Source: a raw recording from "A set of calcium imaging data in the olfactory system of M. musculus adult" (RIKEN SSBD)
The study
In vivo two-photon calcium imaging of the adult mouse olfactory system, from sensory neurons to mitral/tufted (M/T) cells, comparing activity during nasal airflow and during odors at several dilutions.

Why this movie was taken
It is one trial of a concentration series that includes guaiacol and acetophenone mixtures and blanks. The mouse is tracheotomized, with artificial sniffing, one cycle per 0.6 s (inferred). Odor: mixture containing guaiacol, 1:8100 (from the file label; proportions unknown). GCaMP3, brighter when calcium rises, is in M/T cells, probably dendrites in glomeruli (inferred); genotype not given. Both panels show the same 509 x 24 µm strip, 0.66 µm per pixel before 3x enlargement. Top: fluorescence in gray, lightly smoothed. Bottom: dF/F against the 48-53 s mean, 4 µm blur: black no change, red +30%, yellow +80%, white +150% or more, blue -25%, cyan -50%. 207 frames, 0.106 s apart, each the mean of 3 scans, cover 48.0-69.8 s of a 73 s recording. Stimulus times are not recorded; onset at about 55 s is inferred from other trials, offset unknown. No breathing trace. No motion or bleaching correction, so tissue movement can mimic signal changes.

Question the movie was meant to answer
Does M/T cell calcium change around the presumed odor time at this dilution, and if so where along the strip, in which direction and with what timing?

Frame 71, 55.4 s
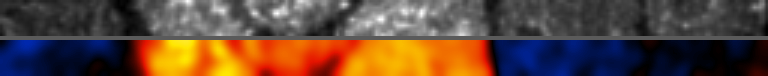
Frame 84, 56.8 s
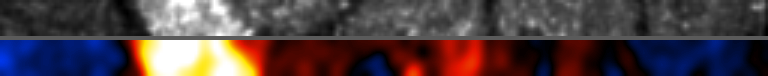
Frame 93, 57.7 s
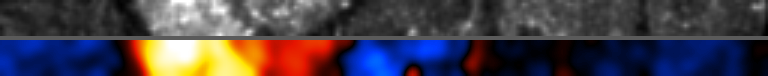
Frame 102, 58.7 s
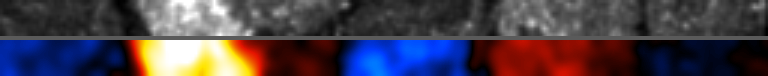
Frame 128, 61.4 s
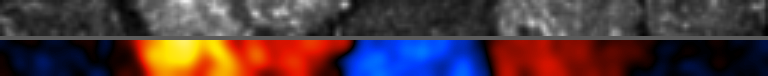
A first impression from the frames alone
One odor exposure strongly excites the central glomerulus, then silences it for several seconds beyond the probable odor end. Frames: the central glomerulus peaks near 110% at 55.7-55.8 s, is about 12% at 56.8 s, then stays about 15-25% below its mean, nearly without sniff rhythm, until about 65 s. The strongest territory stays at 50% or more until about 62 s and never goes negative. The notes report the same sequence in other odor trials, with shallower suppression at higher concentration, but not in a blank. Known: M/T calcium can fall through inhibition or reduced sensory input. Inference: losing the rhythm as well as the mean suggests that airflow input is also blocked or shunted. Sensory axons could be depressed or depolarization-blocked after the first sniffs, or intraglomerular inhibition could be long-lasting. Deeper suppression at the weaker dilution is not what simple dose-dependent adaptation predicts. The sequence is firm; the mechanism is not.

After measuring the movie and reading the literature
Glomerulus fires, then loses its breathing rhythm
In one patch of one mouse's smell centre, all four odor trials examined gave a brief burst of activity followed by about seven to nine seconds in which even the normal response to each artificial sniff disappeared, while a no-odor trial kept it; why this happens was not tested.

The cause could not be tested: only mitral/tufted calcium was imaged, so lost sensory input and strong inhibition look alike. What can be tested is the sequence, and it holds.

Without odor, most territories brighten once per 0.6 s sniff. At odor time the central glomerulus rises to 108% at 55.8 s, crosses its pre-odor mean by 57.05 s and settles 22-26% below it until about 65 s. Its sniff rhythm is under a quarter of normal for 8.6 s here and 6.9-8.1 s in three other odor trials: 4 of 4, against 0 of 1 blank. The residue is 4-9% of baseline, close to noise, and an artificially added 1% rhythm was recovered. Frame averaging keeps 95% of such a rhythm, the tissue shifts at most about 0.2 µm, and neighbours keep oscillating, so averaging, motion and sniff failure fail as explanations. The rhythm returns within 0.043 cycle of its old phase in 4 of 4, and larger than before in 3 of 4.

Two supporting arguments fail. The weaker dilution is not more deeply suppressed: the silent level varies only 1.03-1.09-fold between odor trials, the pre-odor level 1.32-1.38-fold. And the strong territory 'never goes negative' because it started low and almost rhythmless; from a normal start it falls about 10% in 2 of 2 trials, though it is never silenced.

The common floor suggests that activity simply reaches rest. My preferred account (about 55%, inference) is that sensory neurons or terminals stop following odor and airflow after the burst. Others' imaging ties mitral/tufted suppression to reduced glutamate, and habituation after long odors to the periphery. Three measurements go against it. A far-left glomerulus is silenced for 3.9-4.7 s in 4 of 4 odor trials without visible excitation. The strong neighbour bursts and keeps its rhythm. In the acetophenone-mixture trial rhythm partly returns during odor, then disappears again from about 61.6 to 67 s. Long-lasting inhibition within the glomerulus (28%) remains open.

Limits: one mouse, one glomerulus, one trial per dilution, no repeat at 1:8100, inferred odor times, unknown mixture proportions. The likely source paper could not be read, and may plot these trials. The nearest opened paper, PMC13066794, reports seconds-long suppression after odor in mouse mitral/tufted glomeruli. Left as possibly new: loss of the airflow rhythm with same-phase return, and the common floor. I score it a new case of a known kind.

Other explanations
1. Long-lasting intraglomerular inhibition of M/T cells (GABA-A/B, dopamine). About 28%. For: fits a floor and could be renewed at odor end (A2700). Against: must hold off nearly every sniff for 7-9 s; glutamate imaging rarely found M/T suppression without reduced input.
2. Lateral inhibition from driven neighbours. About 12%. For: A is silenced during odor without excitation; E dips at onset. Against for D: silence occurs whether B (G8100, A2700) or E (G300, G100) is the strong neighbour, and outlasts the fall of B.
3. Antagonism or inverse agonism by a lingering mixture component. About 4% for D, more plausible for A. For: sensory-neuron mixture suppression is documented. Against: D is strongly excited first.
4. Motion, focus, bleaching, averaging, display or excerpting. Under 1%. Shift at most 0.8 enlarged px, about 0.2 µm; no duplicated frames; no zero pixels in D. Averaging three scans leaves 95% of a 0.6 s rhythm, and added rhythm is recovered. The blank, processed alike, keeps its rhythm. Display does distort depth: -26% dF/F is -50% after subtracting the display floor. The 48-53 s baseline created the apparent dose effect and B's apparent immunity.
5. Sniff failure. Excluded: other territories oscillate in the same frames.

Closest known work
Nearest: PMC13066794 (opened). Same: two-photon imaging of mouse M/T glomerular dendrites, acetophenone among the odors, 5 s odor; glomeruli excited during odor are suppressed after it for seconds. Differs: awake mice, single odors at fixed concentration; mixtures and concentration left untested; no airflow-rhythm analysis in the passages read.
PMC8059884 (opened). Same: M/T glomerular dendrites, adapting, suppressive and biphasic responses (biphasic 3.5% of pairs), suppression tracking glutamate. Differs: suppression scored only to 500 ms after odor; no seconds-long rhythm loss in the passages read.
PMC4585128 (opened): M/T glomerular depression after 30 s odor, assigned to the periphery; reduced odor responses over minutes, not lost basal rhythm.
PMC7335155 (opened): sensory-neuron mixture antagonism. PMC7378796 (opened): sniff-locked activity partly from mechanosensation. Lecoq 2009, peripheral adaptation at high odor concentration: not available, known only through checks.
Left as possibly new: loss of the airflow rhythm for 7-9 s with same-phase return, and a common floor across four odor trials.

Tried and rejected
- Deeper suppression at weaker dilution: rejected; the floor differs 1.03-1.09-fold, the pre-odor level 1.32-1.38-fold.
- B as a never-suppressed control: rejected for the mean, since its baseline was already low; still valid for rhythm, which B never loses.
- My earlier wording that the rhythm returns larger: narrowed to 3 of 4; same-phase return is also seen in A.
- Silence as specific to D or requiring a burst: rejected by A, 4 of 4.
- Motion, focus, duplicated frames, clipping, frame averaging: not supported.
- Sniff failure: rejected.
- A further trial, Mouse2_10: not in the list.

